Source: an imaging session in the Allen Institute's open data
# A motor cortex neuron that strengthens after the score levels off, among cells that fall silent around each drink

For 17 minutes, one neuron in a mouse's motor cortex controlled a water spout. The mouse missed 6 of its first 17 trials and only 2 of the next 75. The task was made easier at that point, which explains about half of the improvement. The neuron then kept changing: its activity around reward grew by about two thirds while the mouse became no faster.

The surrounding cells had their own business. Two fired as the spout came in, even when the controlling neuron stayed almost quiet. Six fell silent around each drink. Another fired hardest when the mouse kept licking for longer than usual. In this small patch of cortex, the seconds around a drink were divided among different cells.

## The circuit and the experiment

Excitatory neurons in layer 2/3 of primary motor cortex receive input from sensory cortex, other frontal areas and the thalamus. They excite one another, share local inhibition, and drive the deeper cells that project to the brainstem and spinal cord. It is usually hard to say what one of them contributes to behaviour. A brain-computer interface settles that by design, making reward depend on a single chosen cell, the conditioned neuron. In a larger study of this task, mice raised that neuron's activity within tens of trials while most surrounding cells changed little (Daie and colleagues, 2026, bioRxiv preprint).

Here the mouse was a head-fixed female, nearly nine months old, whose excitatory neurons made the calcium indicator GCaMP6s. Twenty-seven hand-picked cells were followed 125 µm below the surface, in upper layer 2/3, at 19 frames per second. They were recorded for 4.6 minutes at rest and, after a short warm-up, through 92 trials.

Each trial began with the spout withdrawing out of reach and a sound cue. Whenever the conditioned neuron's fluorescence exceeded a threshold, the spout stepped closer, and brighter fluorescence made it step faster. If it covered 6 mm within ten seconds, a lick released water. The spout followed the neuron with a delay of about 0.1 s. A pulse of blue light followed every trial.

Activity below is given as percent above a cell's baseline fluorescence, with the glow shared by the whole field removed, although the spout responded to that glow too. A transient is an abrupt rise of roughly 40% or more, probably several spikes. The mouse sat in a tube, and body movement can be judged only from licks and from small displacements of the brain.

## 1. A lower threshold explains part of the improvement

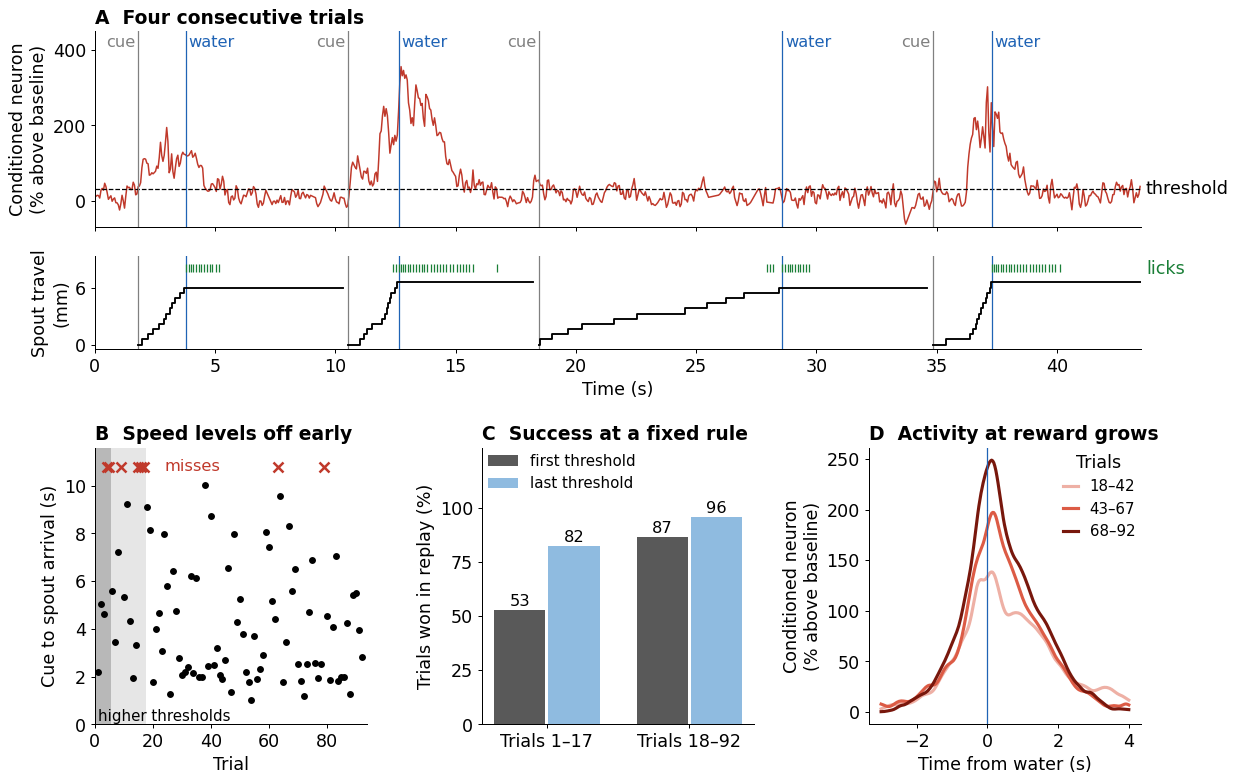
The threshold began 56% above the conditioned neuron's baseline. It was lowered to 46% by trial 6 and to 31% by trial 18, where it stayed (shading in panel B). Success rose from 65% before that last change to 97% after it. The median time to bring in the spout, counting misses as slowest, fell from 5.6 to 3.4 s.

The final threshold lay close to the noise, so the spout could creep forward with no clear burst, as in the third trial of panel A. About a quarter of all later steps came while the neuron showed no clear activity of its own. Replaying recorded fluorescence through the spout's rule shows how much this mattered. The neuron's activity at rest, with no cue and no water, would have won 34% of trials at the first threshold and 73% at the last. The twelve least active cells, scaled to the same brightness, would typically have won 4% and 14%. Under the final rule, three of the six early misses would have been successes.

The neuron improved as well (panel C). Held to the first threshold throughout, it would have won 53% of the first 17 trials and 87% of the rest. Held to the last, its median time would still have fallen from 4.9 to 3.4 s. This may be learning, or recovery from the bad run that preceded the easing.

Its transient rate rose only modestly from rest to task, from 7.4 to 9.8 per minute, but bursts above 150% rose from 1.5 to 3.6 per minute. Of its task transients, 85% fell within trials, which made up 44% of the time. Much of that is built in, because a burst ends a trial and the next cue waits for quiet: imaginary trials run by those rules on the same activity caught 70%. Still, after trial 17, 47% of trials finished within 3 s, against 31% when the cues were shifted to arbitrary times (p < 0.01). Input recruited at the start of a trial probably helps gather the cell's firing into the useful window.

## 2. Activity at reward grew after speed had levelled off

From trial 18 onwards the rule was fixed. Across successive thirds of those trials, the conditioned neuron's activity in the two seconds around water delivery averaged 102%, 136% and 168% (panel D above; rank correlation with trial number 0.36, p = 0.002). This gain of 66 percentage points was the largest among the 27 cells. The next largest was 26. The trend was unchanged after allowing for brain displacement, shared background glow and trial duration.

Part of the growth was reliability. Trials won by creeping, with little or no burst, fell from seven to five to none. On the remaining trials the burst grew by about a third, from 127% to 169%, a borderline trend (p = 0.055).

The mouse gained no measurable speed. Median times in the same three blocks were 3.2, 3.7 and 2.8 s, with no trend (correlation −0.07). A slow trial was mostly spent waiting while the spout crept. In trials lasting under 3 s, the burst began about 0.8 s after the cue. In successes lasting over 5 s, it began at about 5.9 s. Once it began, the spout typically arrived within a second. A taller burst can shorten only that last part, and 65% of the above-threshold signal came after the spout had already arrived, much of it the indicator's slow afterglow.

The growth resembles the selective strengthening reported by Daie and colleagues, who also found changes in local connectivity after learning. One possible mechanism is that reward strengthens whichever inputs were active just before it. That would enlarge the burst without necessarily making it start sooner. The rise was uneven, however, and the few early successes, which had to clear higher thresholds, already averaged 134%. The neuron's tallest burst of all came at rest, so it seems to have used an existing capacity more often. No unrewarded control period shows what it would have done anyway.

## 3. Companion cells fire with the approach, but can do so without the conditioned neuron

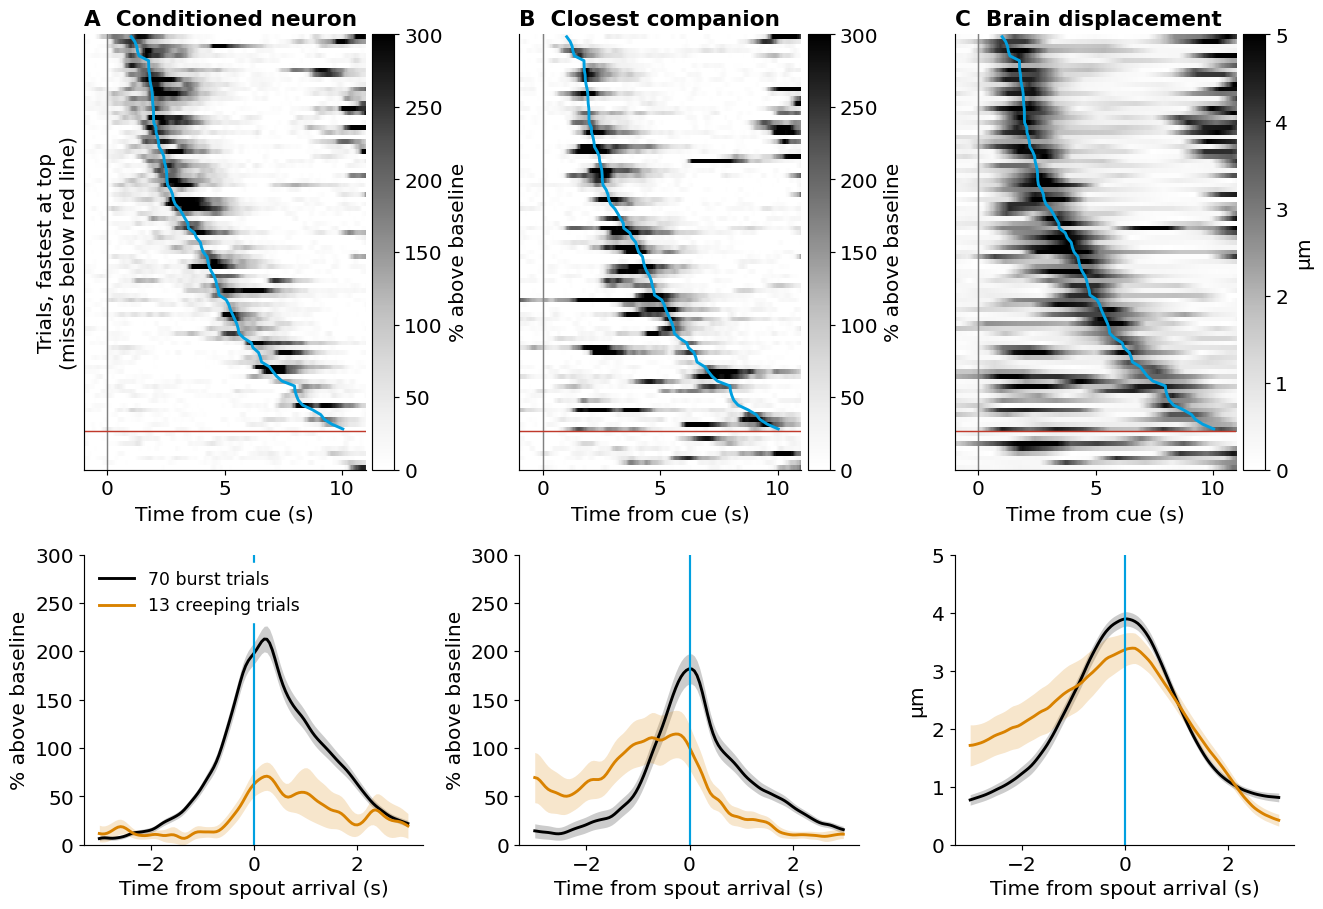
Two other cells became active as the spout came in, on 78% and 43% of successes, and a third sometimes gave a brief response around the first rewarded lick. The body moved too: the brain shifted by about 4 µm at the spout's arrival (blue lines). The closest companion, meaning the cell whose activity most resembled the conditioned neuron's, had a correlation with it of 0.38 during the task and 0.00 at rest. This could suggest a newly formed assembly, or simply a movement that drives both cells.

Single trials fit neither account well. On 13 of 83 fully recorded successes the spout crept in while the conditioned neuron stayed weak. In the last second of those trials it averaged 28%, against 126% on the others. The companion was about as active either way in that second (110% against 125%), although on creeping trials it started earlier and reached only half the usual level at arrival. The brain moved about as much (3.1 against 3.4 µm). Across all successes, the sizes of the two cells' bursts were unrelated (correlation 0.06). Their order also varied. On fast trials where both fired, the conditioned neuron led in 22 of 26, typically by 0.5 s. On slow trials the companion tended to lead.

Both cells rose and fell with brain displacement over time (correlations 0.47 and 0.54). But only the companion's burst size scaled with it from trial to trial (0.38, against 0.09 for the conditioned neuron). At rest, 33 of the conditioned neuron's 34 transients came with the brain displaced by less than 1 µm. Its bursts are therefore unlikely to be image motion, and gross movement alone did not guarantee one. A particular movement of the paw, whiskers or tongue could still be responsible.

Movement-related activity is widespread in the mouse brain (Wang and colleagues, 2025, Nature Neuroscience). The companion may sense the approaching spout, but it also fired on seven of the eight misses, so it more likely follows the mouse's effort or its preparation to drink. The task may simply bring two separately driven cells into the same second. Their correlation is poor evidence of a new connection.

The approach activity ended sharply. The conditioned neuron's transient rate fell from 75 per minute shortly before water to 3 per minute a quarter to half a second after it. The companion's fell from 55 to 3. Licking continued at about nine licks per second, so these cells belong to obtaining the water more than to drinking it.

## 4. Six cells fall silent around each drink

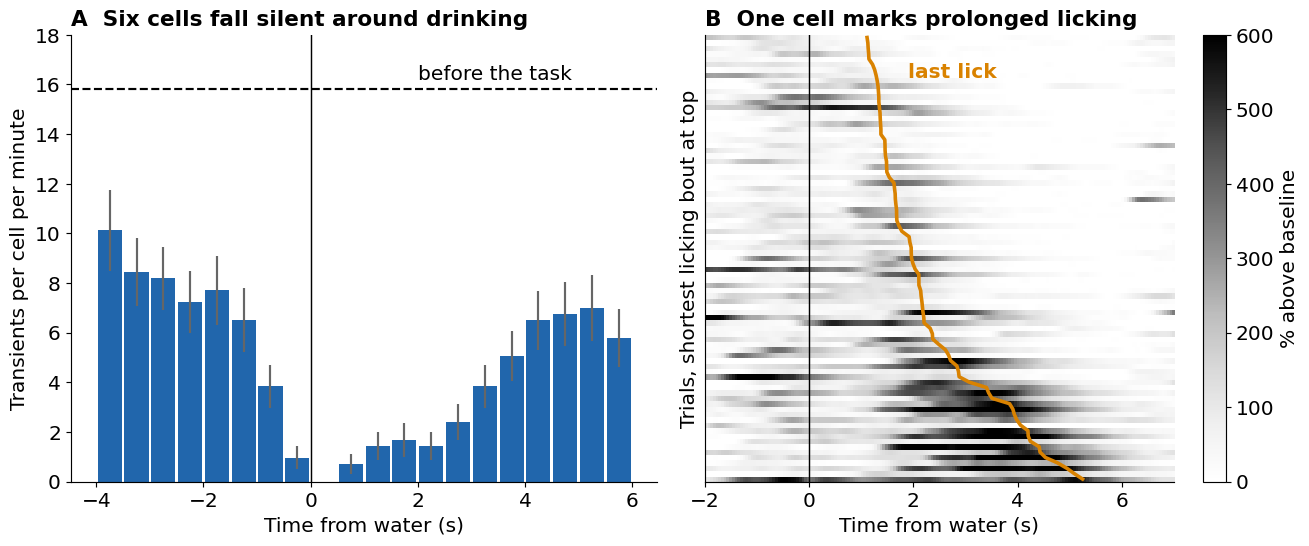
Six of the 27 cells, or 22%, were suppressed around reward (panel A). At rest they averaged 15.8 transients per cell per minute, and over the task 6.4. Between 0.2 and 2.2 s after water they averaged 1.1. In the first half second after water, across 83 rewards, they were all but silent. They recovered over about four seconds. The suppression appeared in both odd and even trials, and with or without the shared background removed.

Water itself cannot have started it, because the decline began about a second earlier, as the approach cells and the body became active. Nor did it simply mark the end of a trial. After the eight misses, these cells produced 10 transients per minute in the same window. During the missed trials they ran at 14 per minute, close to their resting rate.

That could mark lapses of engagement, but the cells gave no advance warning. Their activity in the two seconds before a cue did not predict how long the trial would take (correlation 0.07). They seem to reflect what the mouse is doing at the moment.

Two mechanisms are plausible. The approach cells and their inputs may recruit inhibitory neurons that silence the others. Alternatively, movement may remove the slow swings of voltage that make some neurons fire at rest. That second mechanism has been shown in deeper motor cortex neurons (Schiemann and colleagues, 2015, Cell Reports). Calcium signals from excitatory cells cannot distinguish the two.

## 5. One cell marks prolonged licking

The most active cell during the task separated two kinds of drinking (panel B above). When licking ended within 2 s of the water, as it did on 43 trials, the cell averaged 35% between 2 and 4 s after delivery. When licking lasted beyond 3 s, on 19 trials, it averaged 381%. The correlation with bout length was 0.77, and it held after allowing for time in the session.

This was more than a count of licks. In the first second after water, when the mouse always licked quickly, the cell's activity was similar before short and long bouts (83% and 102%). Its large bursts came in the extension of a bout, when the rhythm had slowed from about nine to about seven licks per second. They stopped with the tongue: transients fell from 36 per minute in the second before the last lick to 5 in the second after.

The cell may take part in a late phase of drinking, perhaps searching the spout for remaining water or a change of posture. It also fired at rest and before the spout arrived, so it is not dedicated to that phase. Whether it prolongs licking or only reports it is unknown.

## 6. Other cells change their roles within minutes

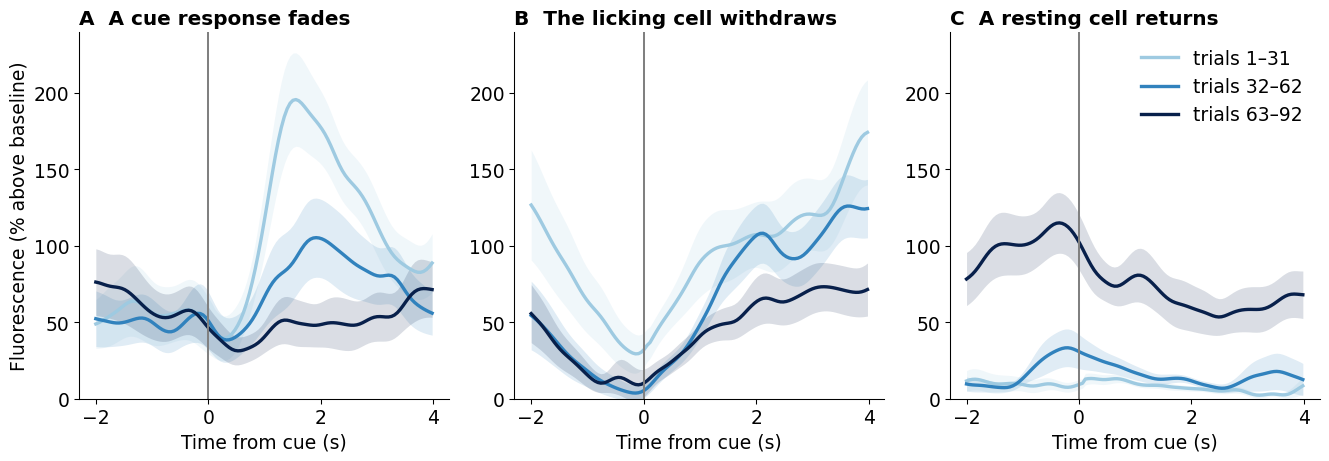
One cell initially fired a large response peaking about 1.5 s after the cue (panel A). Across thirds of the session, this rise above its preceding level shrank from 113% to 45% to 1%. Late in the session the cell still produced 9.5 transients per minute, and its largest were as tall as before. It had lost its link to the cue.

The licking cell also withdrew from the trials (panel B). Its average activity between cue and outcome fell from 115% to 70% to 45%. This cell had a history: the rig had been set to use it as the conditioned neuron during the rest period. Ten warm-up trials followed, all successful, with a median time of 2.3 s, and the switch to the new neuron was first recorded after them. It probably drove those trials, although no traces from them are available. Its decline could be the fading of a strategy that no longer paid. That is a guess, and ordinary habituation would look similar.

One of the six suppressed cells went the other way (panel C). It produced 21 transients per minute at rest, then only 1.7 and 3.3 in the first two thirds of the task, and 15 in the last third. It returned both within and between trials, but still went quiet around each drink. Over the same period the median licking bout shortened from 2.3 to 1.5 s. Declining thirst or arousal may have let part of the resting pattern back in, although the mouse still succeeded on 28 of its last 30 trials.

These three cells were picked because their changes stood out, so they show what can happen and not how common it is. Drifting focus is an unlikely cause, since the baseline brightness of every cell changed by less than 10% during the task.

## 7. A light pulse dims the field without detectably silencing it

The blue light lasted 1.1 to 3.0 s, starting 2.25 s after water or at the time-out. The rig logged it as photostimulation, and the mouse had received two brain injections, but neither the light's target nor the injected material is recorded. It may therefore have been an optogenetic manipulation, and no trial went without it. Fluorescence in the quieter cells dropped by 3.6% when it began and recovered by 3.1% within a few tenths of a second of its end. The recovery was seen in 24 of 27 cells.

The cells kept firing through it. Because the pulse varied in length, moments beyond its first second could be compared with the light on and off. The transient rate with the light on was 1.19 times that with it off, inside the chance range of 0.77 to 1.29. The dimming could be an optical effect or a weak action on the tissue. It cannot explain the silence of the six suppressed cells, which began about three seconds before the light and was absent after misses, when the light also came on.

## What this session adds

These are 27 selected cells in one mouse, and 12 of them produced fewer than two transients per minute during the task. Among the rest, a successful trial had a clear order. The conditioned neuron and its companions rose as the spout approached, while six other cells went quiet. The approach cells stopped within half a second of the water. A different cell took over if licking went on, and the suppressed cells returned a few seconds later.

Reward depended on only one cell in this sequence, and that cell's activity at reward grew the most. Yet the score was an incomplete guide to the change. Its early rise mixed an easier rule with a more effective neuron, and later speed depended mostly on when the burst began. What starts the burst within a second on one trial and only after six on another is the main question this recording leaves open.

